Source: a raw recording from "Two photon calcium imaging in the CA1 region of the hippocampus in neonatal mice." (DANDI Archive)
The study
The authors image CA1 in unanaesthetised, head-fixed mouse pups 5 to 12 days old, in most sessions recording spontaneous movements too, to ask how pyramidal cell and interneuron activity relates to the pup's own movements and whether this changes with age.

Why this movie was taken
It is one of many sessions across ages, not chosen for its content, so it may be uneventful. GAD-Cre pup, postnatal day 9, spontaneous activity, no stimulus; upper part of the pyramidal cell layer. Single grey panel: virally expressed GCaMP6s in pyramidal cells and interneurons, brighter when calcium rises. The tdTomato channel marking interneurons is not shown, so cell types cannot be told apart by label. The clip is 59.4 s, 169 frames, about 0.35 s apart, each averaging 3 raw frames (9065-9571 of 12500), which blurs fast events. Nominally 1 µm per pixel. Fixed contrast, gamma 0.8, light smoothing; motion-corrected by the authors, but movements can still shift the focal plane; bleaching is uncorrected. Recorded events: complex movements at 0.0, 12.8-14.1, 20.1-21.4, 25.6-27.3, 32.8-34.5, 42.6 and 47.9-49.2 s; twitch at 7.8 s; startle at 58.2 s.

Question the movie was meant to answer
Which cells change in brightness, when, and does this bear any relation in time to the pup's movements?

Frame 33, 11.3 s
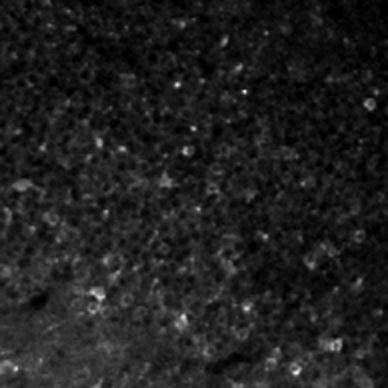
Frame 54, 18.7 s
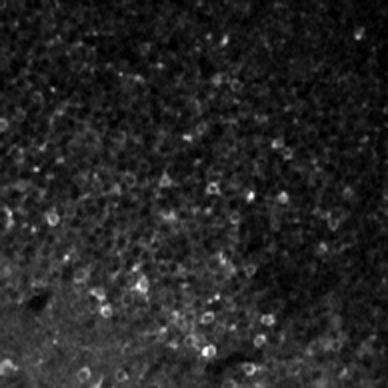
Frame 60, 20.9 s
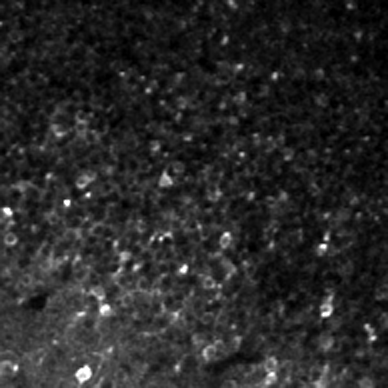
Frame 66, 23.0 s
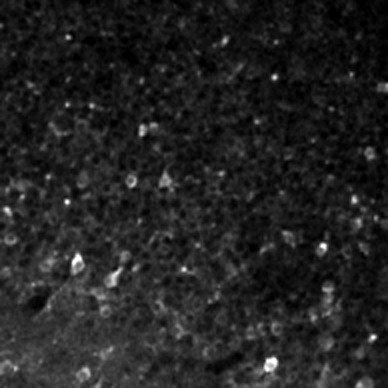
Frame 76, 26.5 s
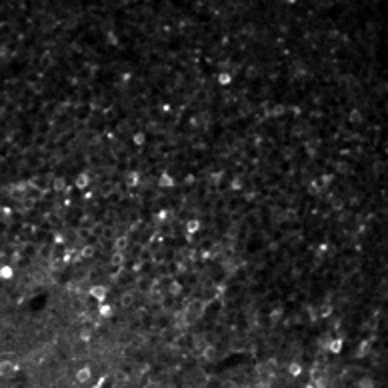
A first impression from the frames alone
Layer-wide bursts and the movement-linked set can occur without each other. Seen: around the 7.8 s twitch, and at 38.2 and 53.7 s with no movement near, many somata and the neuropil brighten while the compact spots rise only modestly or stay low. After 20.1 s the spots become brilliant without a layer-wide surge. Inference: two inputs reach this plane, one network-generated and one tied to larger movements. If so, averaging all cells around movement would mix two processes and could hide an age-dependent change in either.

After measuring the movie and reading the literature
One layer-wide burst spared the movement-linked structures
In a nine-day-old mouse pup, about thirty hippocampal structures tended to light up with each larger movement and were quiet during one clear wave of activity in the surrounding layer, but this was firm for only one of five such waves, and the set never lit up far from a wave.

The claim that the movement set and layer-wide bursts can occur without each other survives only narrowly. The set stayed out firmly in one of five bursts without a complex movement, at 53.7 s, and was never seen far from a layer wave: 0 of 6 movements.

CA1 at this age shows waves of calcium every few seconds. Thirty structures chosen on five complex movements responded to the sixth in 6 of 6 tests, mean 0.97 SD against a 99% limit of 0.22. This is a group tendency: 101 of 180 held-out responses passed 0.5 SD, against 18-20% of all structures. They are not a class of compact spots; size does not matter.

A set chosen for six moments is low elsewhere by construction, so I compared it with sets chosen identically at other times. At 53.7 s its level was at percentile 0.2. The twitch burst at 7.8 s was at 4; those at 38.9, 41.0 and 55.9 s at 23, 17 and 8. Measured as a change from local baseline, none of five was below 5%. I withdraw my first reading of 38.9 s, where decay from the previous movement sat in the baseline. In the same pup's other session the cleanest large burst (36.4 s) found the set at an ordinary level.

The reader's converse example, 20.1 s, follows a layer peak at 19.4 s. The order is layer first, set next: the layer rises before complex movements (p 0.029) and falls after (p 0.05), and the set turns on 0.4-0.8 s after onset. The rise recurs in one of three other movies and is absent from this pup's other session.

Could the data handling have made this? Averaging three raw frames blurs timing to about 0.35 s, too little to make a 2 s rise, but slow GCaMP6s decay contaminates baselines, as above. A single optical plane mixes in out-of-focus signal; the 53.7 s result holds with neuropil factor 0, 0.7 or 1. Fixed contrast saturates 0.03% of pixels. Focus shift is a poor full explanation. The minute-long excerpt is the main limit: few bursts are free of movement.

The source paper, PMC9363116, already reports movement-activated interneurons, pyramidal activity that falls after movement past P9, GABAergic axons in this layer active with movement at P9-10, and a small build-up at P12. Cell type and inhibition are inferred here, since the red label is absent; separate inputs are untested. What is left is a single-clip example of a known division, with a weak lead on build-up at P9.

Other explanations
(a) Movement-tuned pyramidal cells or dendrites instead of interneurons. For: small discs could be dendrites cut across. Against: nothing decisive without label. About 25%.
(b) One shared process, the set following the layer at a lag. For: lag about 1 s, r 0.57; all 6 set events near layer peaks; 3 of 5 bursts show no unusual quiet. Against: quiet at 53.7 s; set rising while the layer falls at 20.1 and 42.6 s. About 15%; a movement-gated link cannot be excluded.
(c) Selection: a set chosen for activity at six moments is low elsewhere. The matched control shows this accounts for much of it: 3 of 5 levels fall inside its 5-95% range. It does not account for the held-out movement response or the 53.7 s level.
(d) Focus shift in movement. Static structure is nearly unchanged when brightness-matched, and the set outlasts movement end by 0.9-2.0 s at half-fall, though GCaMP6s decay would prolong real signals and not a focus jump. About 7%.
(e) Two separate inputs, as the first reader inferred: untested; imaging one plane cannot identify inputs, and feedback inhibition in one network would give the same pattern.

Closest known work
PMC9363116 (opened), the nearest: same dataset. Same: a movement-activated subset, a layer quieter after movement, a build-up before movement at P12. Differs: session averages by label. Left as new: only a single-clip example at P9, one burst without the subset, and a build-up of about 2 s not seen in two of three other movies.
PMC9762703 (opened at movement passages): CA1 network bursts peak in the second postnatal week after inhibition emerges. Same: recurrent bursts. Differs: mostly under nitrous oxide; no movement-linked subset in the passages read.
PMC10217913 (abstract only): sensory stimulation evokes early sharp waves; no cell subsets.
PMC11501041 (abstract only): adult interneuron networks and synchrony.

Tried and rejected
Set defined by compactness: rejected. Layer-free set event at 20.1 s: rejected. Exclusion at 38.9 s: withdrawn, decay in the baseline. Exclusion in the same pup's other session: not repeated cleanly. First shift null (99% 0.96) allowed near-identity shifts; replaced in a check. Fixed burst ensemble: held-out 0.33, p 0.012, but the onsets include bursts leading into movements and burst overlap is at chance, 1.03, so left open. Ramp before movement as a P9 rule: fails in 2 of 4 movies. Full-session tests need the raw file and could not be run. rec_15974677 not opened.

